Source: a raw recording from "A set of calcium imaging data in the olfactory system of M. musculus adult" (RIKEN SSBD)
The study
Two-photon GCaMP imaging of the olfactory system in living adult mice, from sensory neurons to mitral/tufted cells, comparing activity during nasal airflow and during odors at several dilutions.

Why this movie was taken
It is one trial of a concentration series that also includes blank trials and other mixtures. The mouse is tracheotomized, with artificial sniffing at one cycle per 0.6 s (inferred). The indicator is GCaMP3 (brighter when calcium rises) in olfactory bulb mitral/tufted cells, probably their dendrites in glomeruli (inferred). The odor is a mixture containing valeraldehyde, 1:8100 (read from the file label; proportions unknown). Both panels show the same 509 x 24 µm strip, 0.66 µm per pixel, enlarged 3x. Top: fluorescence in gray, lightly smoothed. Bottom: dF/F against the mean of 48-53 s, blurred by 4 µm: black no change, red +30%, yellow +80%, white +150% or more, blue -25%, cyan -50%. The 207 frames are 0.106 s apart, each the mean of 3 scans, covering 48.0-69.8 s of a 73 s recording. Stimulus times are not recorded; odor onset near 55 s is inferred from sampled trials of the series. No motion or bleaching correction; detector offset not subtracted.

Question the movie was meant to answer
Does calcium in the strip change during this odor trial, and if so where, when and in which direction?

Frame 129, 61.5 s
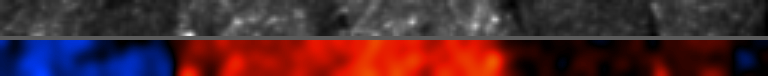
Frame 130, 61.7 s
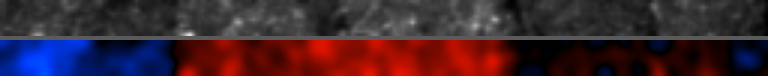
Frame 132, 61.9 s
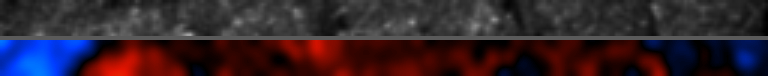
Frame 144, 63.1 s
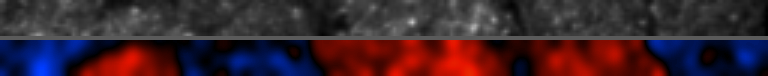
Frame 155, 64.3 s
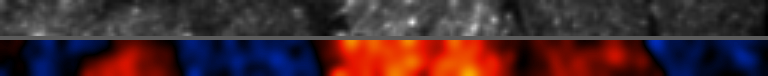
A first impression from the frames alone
Adjacent territories show opposite after-effects at odor offset. Seen: as the main zones collapse, the bright-spot area falls from about 15% to 33% below baseline and stays more than 20% low for about a second. The dim area right beside it climbs from about 9% below to about 16% above and resumes sniff pulses. During the odor the order was reversed early on: the bright-spot area rose to nearly 50% while the dim area was low. The oblique dividing line is the same in both phases, which points to a real glomerular border. Inference: the bright-spot glomerulus may have been excited and adapting. Weak odor drive would have masked lost airflow drive, and removing the odor would expose the undershoot. The dim glomerulus looks like one that is suppressed and then released. Reciprocal inhibition between the two could give the same mirror image.

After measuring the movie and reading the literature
Neighbouring smell units part ways after odor
When a faint odor ends, one patch of a mouse's smell-processing brain region dips below its resting calcium level while the patch touching it recovers to slightly above; stronger odors produce the same split seemingly before they end, so it is not simply an effect of odor removal, and its cause is untested.

Two limits come first. No test of mechanism could be run: there is one trial per dose, no input imaging, no receptor block and no valve record. And area B's level after offset (+11%) is no higher than its drift in the blank (+10%), so "B overshoots" is not shown at this dose.

The split itself is real. At about 61.5 s of the 1:8100 trial, as the strongly excited zones collapse, A falls to -25%, with all 329 of its pixels below baseline. B steps from about -8% to +12%, with 220 of 226 pixels above baseline, up from 9 of 226 during odor, and its sniff pulses return near 61.8 s. A minus B reaches -35 points, while the blank never leaves -9 to +6. Whole-strip shift is zero in 25 of 25 frames by a method that recovered known shifts, and imposed shifts of 1-2 pixels push both areas the same way by at most 8%. Blurring and averaging three scans soften the border and sniff pulses, and the excerpt ends at 69.8 s; these and the unsubtracted detector offset alter sizes, but would not create opposite signs at a fixed border.

The state "A low, B high" is found in 4 of 4 odor trials and 0 of 1 blank. Only the 1:8100 trial ties it clearly to offset. At 1:100 it starts before the inferred offset in 2 of 2 trials. Thus "after-effect of odor offset" is too narrow.

"Suppressed, then released" fits B: its dip at onset is seen in 3 of 4 odor trials, and its airflow rhythm weakens at onset in 4 of 4. Adaptation in A is weakly supported, since peaks of 37, 23, 10 and 7% precede troughs of -27, -12, -21 and -21%. Reciprocal inhibition is weakened but alive: here B stays low after A is back near baseline, and A fails to predict B in 2 of 4 held-out trials, yet it predicts B moderately in the two 1:100 trials. No fixed combination of the measured zones predicts B in this trial. My earlier argument from distant zone E holds in only 1 of 4 trials.

The most economical reading, at even odds, is that each territory follows its own program of excitation, suppression and returning airflow drive. Whether the cause lies in sensory neurons or bulbar inhibition is open.

The source paper could not be opened and may plot these traces. The nearest paper opened reports post-odor patterns inverted relative to the odor response in mouse mitral/tufted glomeruli (PMC13066794). What remains is a dose-dependent timing in one pair, a modest case of a known kind.

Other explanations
1) Direct A-B inhibition, 0.17. For: adjacency; slow correlations -0.42 to -0.80 in 4 of 4 odor trials, +0.57 in the blank; A predicts B in 2 of 4 held-out trials. Against: B stays low here after A's excitation is gone; A fails to predict B in 2 of 4; offset-window correlations are -0.35, +0.15, +0.37, +0.95.
2) Strongly excited zones C/D/F hold B down, release at their collapse, 0.18. For: B's first pulse follows their fall within one sniff here; held-out correlations 0.68-0.76 in this trial, and F predicts 1:300 with R2 0.39. Against: C, D and F each have negative R2 in this trial, and all four zones together have negative R2 in 3 of 4; at Val 1:100 B averages +14% in 102 frames with C at least as active as when B was silent here. Mixed: at 1:300 B averages only +1.5% in the 38 such frames for C and +1.3% in 37 for F, but +12% in 59 for D. Off-strip or fatiguing inhibition is not excluded.
3) A's dip as adaptation proportional to its own excitation, 0.08. Against: the trough does not scale with the peak in 4 trials, but hidden drive was not measured.
4) Slow drift (arousal, bleaching, baseline choice), movement or focus producing the split, 0.07. For: drift can account for B's above-baseline level at 1:8100 (blank +10%). Against: it does not produce A's fall or the split (0 such frames in the blank) and shift or blur is too small and same-signed.

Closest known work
Nearest, PMC13066794 (opened in part): two-photon calcium imaging of mitral/tufted dendrites in mouse glomeruli; odor ON and OFF population responses are anticorrelated and the inverted OFF pattern outlasts the odor. Same: opposite-going activity after offset. Differs: hundreds of glomeruli, 5 s odors repeated 10 times; the passages read have no touching pair or artificial-sniff dilution series. Left as new: only the timing by dose in one touching pair.
PMC8059884 (opened in part): suppressive calcium responses in mitral/tufted glomeruli nearly always accompany reduced glutamate; favours an input explanation, does not test this pair.
PMC11908152 (opened in part): glomeruli whose response falls with rising concentration, explained by intra- and interglomerular inhibition; resembles A.
PMC7335155 (opened in part): widespread antagonism in mouse sensory neurons; possible input mechanism.
PMC6397952 (opened in part): some mitral/tufted cells respond to concentration decrements; spikes.
PMC13116878 (opened in part): airflow-dependent basal activity allowing graded decreases.
PMC3578271 (not opened; abstract): juxtaglomerular neurons coding odor offset.

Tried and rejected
Fixed-weight gating of B by A, C, D or F, singly or together: fails to predict B in this trial (all R2 negative), but A works moderately at 1:100 and F at 1:300, so it is weakened, not excluded. A's depth scaling with its excitation: not seen in 4 trials. 'Released alongside distant E': withdrawn as a general claim, it holds in 1 of 4 trials. 'B overshoots' at 1:8100: withdrawn, not beyond blank drift. First registration output was truncated, second failed; replaced by a test checked with known shifts. The A-B correlation in the offset window varies in sign and does not support either side.

